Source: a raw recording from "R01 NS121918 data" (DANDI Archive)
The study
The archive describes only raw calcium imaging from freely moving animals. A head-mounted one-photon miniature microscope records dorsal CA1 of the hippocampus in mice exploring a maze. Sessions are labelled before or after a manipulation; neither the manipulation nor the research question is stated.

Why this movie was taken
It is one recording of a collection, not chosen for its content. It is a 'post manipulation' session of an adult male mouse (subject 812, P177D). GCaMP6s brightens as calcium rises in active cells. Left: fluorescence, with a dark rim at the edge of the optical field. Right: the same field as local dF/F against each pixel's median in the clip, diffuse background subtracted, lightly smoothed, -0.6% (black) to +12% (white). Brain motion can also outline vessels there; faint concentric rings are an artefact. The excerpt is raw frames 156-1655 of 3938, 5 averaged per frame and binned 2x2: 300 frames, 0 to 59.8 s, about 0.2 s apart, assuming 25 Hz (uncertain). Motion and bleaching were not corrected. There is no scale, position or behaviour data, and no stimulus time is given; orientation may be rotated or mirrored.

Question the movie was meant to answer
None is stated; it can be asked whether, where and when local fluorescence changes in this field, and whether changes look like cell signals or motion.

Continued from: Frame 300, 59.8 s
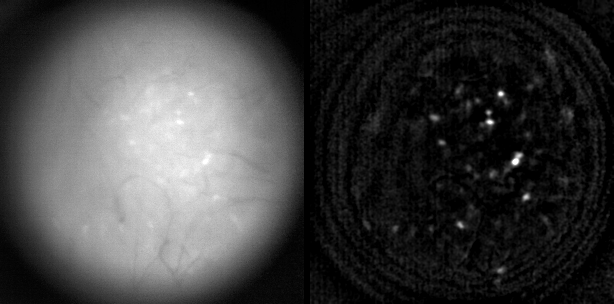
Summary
CA1 pyramidal cells integrate CA3 and entorhinal input while local interneurons keep most of them quiet. Bursts admit calcium, which brightens GCaMP6s until pumps and exchangers clear it. Throughout the minute a small, changing minority of cells stood out at fixed sites, often in raw fluorescence too. Their turnover was ordered. One sequence, led by a left-central cell and followed by cells around and right of the vessel loop, ran at 3.6-5.8, 6.0-7.8 and 10.4-12.0 s and began again at 13.6 s; shorter ordered sets recurred later (20 and 23 s; 31 and 34 s; 36, 56 and 59 s). This is what place cells would give if the mouse repeated parts of a route, although its position is unknown. Between runs came spells of little tissue movement, dimmer diffuse light and a nearly constant set of cells (0.8-2.8, 8.2-9.6, 14.8-16.2, 38.4-39.6 and 50-54 s), probably pauses. One cell right of the loop was active from 49.8 to 55.4 s with one brief dip. Typical signals lasted about three frames (0.6 s labelled), short for GCaMP6s, so labelled time probably runs faster than real time or some time was skipped.

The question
Largely answered. Local fluorescence changes throughout, at compact cell-sized sites across the central and upper field and around the vessel loop, and most changes look like cell signals. Sideways displacement was usually under a tenth of a cell's width and at most about two-fifths (42.2 s), enough to outline vessels but not to hide cells. Fading cells kept their width while losing light, unlike simulated defocus, and the largest turnover (37.2 s) came with almost no displacement. Matched stretches in the same order outnumbered time-reversed ones by about 90 to 3 and nearly vanished when each cell's trace was shifted independently. The paired bright and dark vessel edges at 10.4, 26.4 and 42-43 s are motion. Absolute timing is doubtful, and a small depth shift cannot be fully excluded. Three pre-manipulation recordings from other animals also show brief signals and forward-ordered repeats, so neither can be credited to the manipulation, and nothing here ties activity to place.

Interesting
1. The same cells fire in the same order several times. Repeated laps through the same place fields are the likely cause, with moderate confidence; a stereotyped behaviour could do the same. Repeats 2.4-4.2 labelled seconds apart seem short for laps: mice on one circular track averaged 19 laps in 15 min (PMC8775446). Position tracking with true frame times would test both points.

2. The active set freezes when the tissue is still and the diffuse glow drops 3-8%. The mouse may have stopped inside a few place fields while background activity fell; place cells can encode location during immobility (PMC13400744). A change in illumination or blood volume could also dim the glow. Confidence is low to moderate. Head-acceleration data and a calcium-independent reference would help.

3. Two touching cells at the right-hand vessel tip often fire close together, but the upper leads at 20.0, 23.0 and 41.4 s and the lower at 36.4 s. They may share input yet have offset fields, so that order changes with direction of travel; this is a guess. Demixed traces or two-photon imaging, sorted by running direction, would show whether it holds.

